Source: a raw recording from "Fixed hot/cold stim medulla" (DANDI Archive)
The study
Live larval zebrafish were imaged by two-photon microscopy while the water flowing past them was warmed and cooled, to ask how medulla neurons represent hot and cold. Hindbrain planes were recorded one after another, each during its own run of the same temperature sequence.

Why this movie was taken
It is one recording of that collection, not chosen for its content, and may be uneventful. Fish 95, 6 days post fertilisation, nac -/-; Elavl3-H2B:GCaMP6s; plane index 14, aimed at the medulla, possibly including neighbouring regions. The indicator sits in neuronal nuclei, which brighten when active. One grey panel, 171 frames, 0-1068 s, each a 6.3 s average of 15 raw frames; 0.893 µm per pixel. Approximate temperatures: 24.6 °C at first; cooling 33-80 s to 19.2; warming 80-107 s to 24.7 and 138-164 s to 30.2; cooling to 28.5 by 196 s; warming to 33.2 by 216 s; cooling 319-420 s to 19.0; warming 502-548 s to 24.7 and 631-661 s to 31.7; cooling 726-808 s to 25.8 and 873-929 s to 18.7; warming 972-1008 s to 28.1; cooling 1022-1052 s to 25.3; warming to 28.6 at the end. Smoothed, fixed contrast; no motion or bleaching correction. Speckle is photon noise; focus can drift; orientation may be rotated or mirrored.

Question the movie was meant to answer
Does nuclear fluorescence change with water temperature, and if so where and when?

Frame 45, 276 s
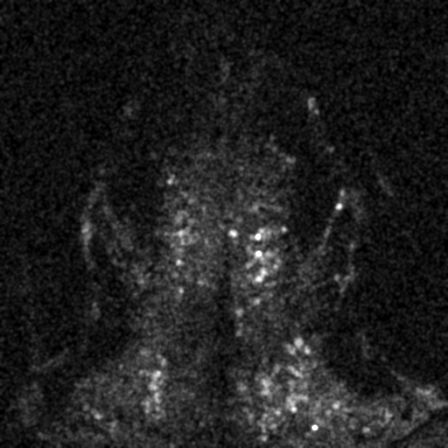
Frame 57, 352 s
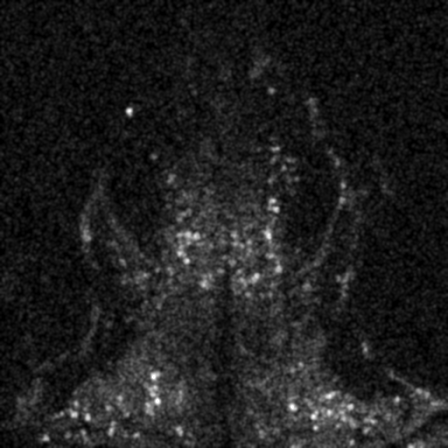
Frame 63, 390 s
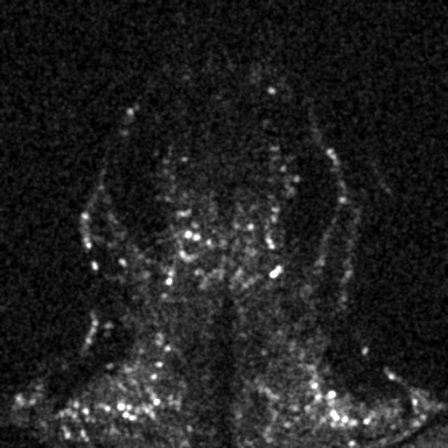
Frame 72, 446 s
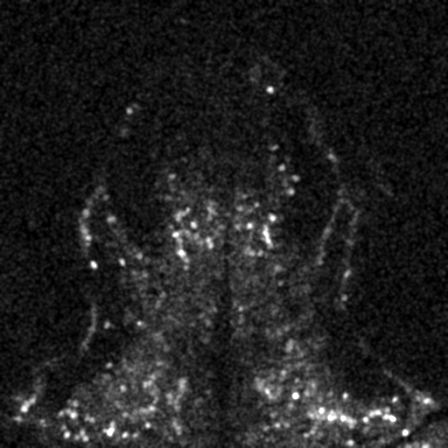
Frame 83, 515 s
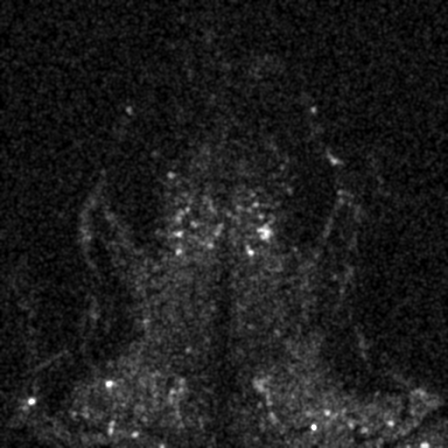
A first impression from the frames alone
The same one-sided broad-end group lights up in two small coolings within warm water. The group appears near 29 °C at 182-188 s and again near 27-26 °C at 1030-1049 s. Both coolings are small drops straight after heating, and the midline clusters barely respond as a whole. At least two nuclei lie in matching places, and the skin pattern is fairly steady. The cells may signal relief from warming or small negative temperature steps, separately from deep-cold cells. Delayed firing after warming is also possible, and some nuclei nearby are bright at 547 s at the end of a rewarming, so the group may not be exclusive to cooling.

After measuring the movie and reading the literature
Two hindbrain cells fire as warming turns cooler
In one imaged slice of one young zebrafish's hindbrain, two nerve cells lit up both times the water turned gently cooler soon after being heated, but overlap of this size is close to what chance predicts among the 70 cells in that slice that respond after warming, so a special "cooling relief" group is not shown.

The tests that would establish a relief signal cannot be run here: there are two events, no matched cooling without prior warming in stable focus, and no tail record. The test that could be run, counting coincidences, came out against it.

What is seen is a real repeat. When the water slipped from about 30 to 28.5 C, and again from 28 to 25 C some 14 minutes later, the same two nuclei on the left of the broad end brightened for three or four frames each time; elsewhere they never exceeded z 3.5. Local pattern correlation between episodes was 0.61-0.70. One correction: frame 165 shows a different set, also seen at 546 s.

Focus is the chief artefact, because tissue moves with temperature. Thirty-six focus-matched frames lack the group, and it switches on between frames 29 and 30 with almost no change in skin pattern. Skin is a coarse gauge, so a shift of a few microns remains possible. During the deep coolings the plane lies elsewhere, so silence there says little. Averaging over 6.3 s and smoothing cannot create nuclei at repeated positions, but they blur latency and hide brief movement. A single plane cannot follow a nucleus in depth, and the movie uses nearly all raw frames (1-2565 of 2576), so excerpting is not an issue.

What the cells signal is inferred. In this plane 70 cells respond in one or more of six windows after warming, and 57 do so only once. Two respond in both coolings, against 1.2 expected by independence; other pairs of windows give up to three exclusive cells here and up to 24 in sibling planes. Across whole fields, the second cooling resembles a post-warming hold at 25 C about as much as, or more than, the first cooling (0.60-0.82 against 0.37-0.62). In fish 71 the holds after warming to 27, 29 and 30 C share a pattern with no cooling at all (0.68-0.78). So sparse post-warming activity is the best account (about 70%).

Measurements against that reading: both nuclei stay dark in focused 25 C holds; the left field alone favours the two coolings (0.55 against 0.37); fish 71's 25 C hold does not join the pattern; few cells are consistent across warmings; and overlap between coolings is slightly above independence in four of five movies, though below it in fish 88.

The left-sided arrangement holds in this plane but not at Z11. The record reports no result. The nearest opened paper describes change-tracking thermal neurons in flies. Repeated warming followed by hold, slow or fast cooling, imaged as a volume with tail tracking, would decide.

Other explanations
(1) A distinct relief class needing recent warming plus actual cooling in warm water (about 13%). FOR: both nuclei exclusive to the two episodes, off or fading as rewarming starts, dark in 25 C holds, left-field r 0.55. AGAINST: 2 nuclei, 2 events; exclusive R1+R2 cells 2 of 70 in main vs 3 for pa+pb and 3 for R1+pb; Z5 2 vs 24 for R1+pb; Z3 2 vs 20 for R1+p32; fish 88 3 vs 15 for pb+R2; dark in the slow decline after 33 C (225-300 s, max 1.0). (2) Detector of small negative steps without prior warming (4%). AGAINST: dark at 728-753 s (max 0.6), but that cooling was about 0.04 C/s and focus only partly matched (0.68). Faster coolings at 330-410 and 760-805 s cannot decide because focus has shifted (similarity falling to 0.3-0.4). (3) Focus sweep (5%): focus does follow temperature, and skin pattern is a coarse depth gauge that could miss a shift of a few microns; but 36 matched frames lack the group. (4) Swim or struggle bout, or spontaneous ensemble at reversals (8%): untestable, no tail record.

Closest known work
Nearest opened: PMC10624821 (passages read), fruit fly second-order thermosensory neurons that fire transiently at temperature change in either direction, independent of absolute temperature; it also cites ON/OFF responders at onset or offset of a thermal transient. Same: transient firing at a thermal turning point. Differs: insect, faster steps, no requirement for prior warming tested. PMC4558426 (opened, passages read), ant cold-sensitive cells, one coding temperature change, one a narrow absolute range. Same: change coded apart from absolute temperature. Differs: peripheral, insect. PMC13742151 (abstract only), mouse parabrachial cold-responsive cells mediating cold-induced pain relief; not an offset response. Larval zebrafish heat-circuit work with heat-OFF types (Haesemeyer and colleagues, 2018) is a recalled lead, not tested: search and guessed ids failed. Left as new, at most: post-warming firing in larval zebrafish hindbrain planes; and that may already be published.

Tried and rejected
Focus sweep: unlikely, by focus-matched frames, not excluded. One uniform group across 165-168: rejected, frame 165 is another set. Exclusivity as evidence of a class: fails, count near chance and matched or beaten by other window pairs. One-sidedness as a rule: not supported; Z11 has cells active in both windows on both sides, (378,134) and (381,316). My first claim that cells fire 'whenever warming stops' was too broad: most fire after only some warmings. The first circular-shift null was rough because shifts land on other stimulus events; a check replaces it. The a check traces were chosen because they were active in both windows, so they illustrate only; a check counts are the test. Positive control for the detector: sibling planes give 136-220 post-warming cells. Cannot be run: cooling without prior warming in matched focus; warming-then-hold versus warming-then-cool repeats; tail movement; unaveraged frames.

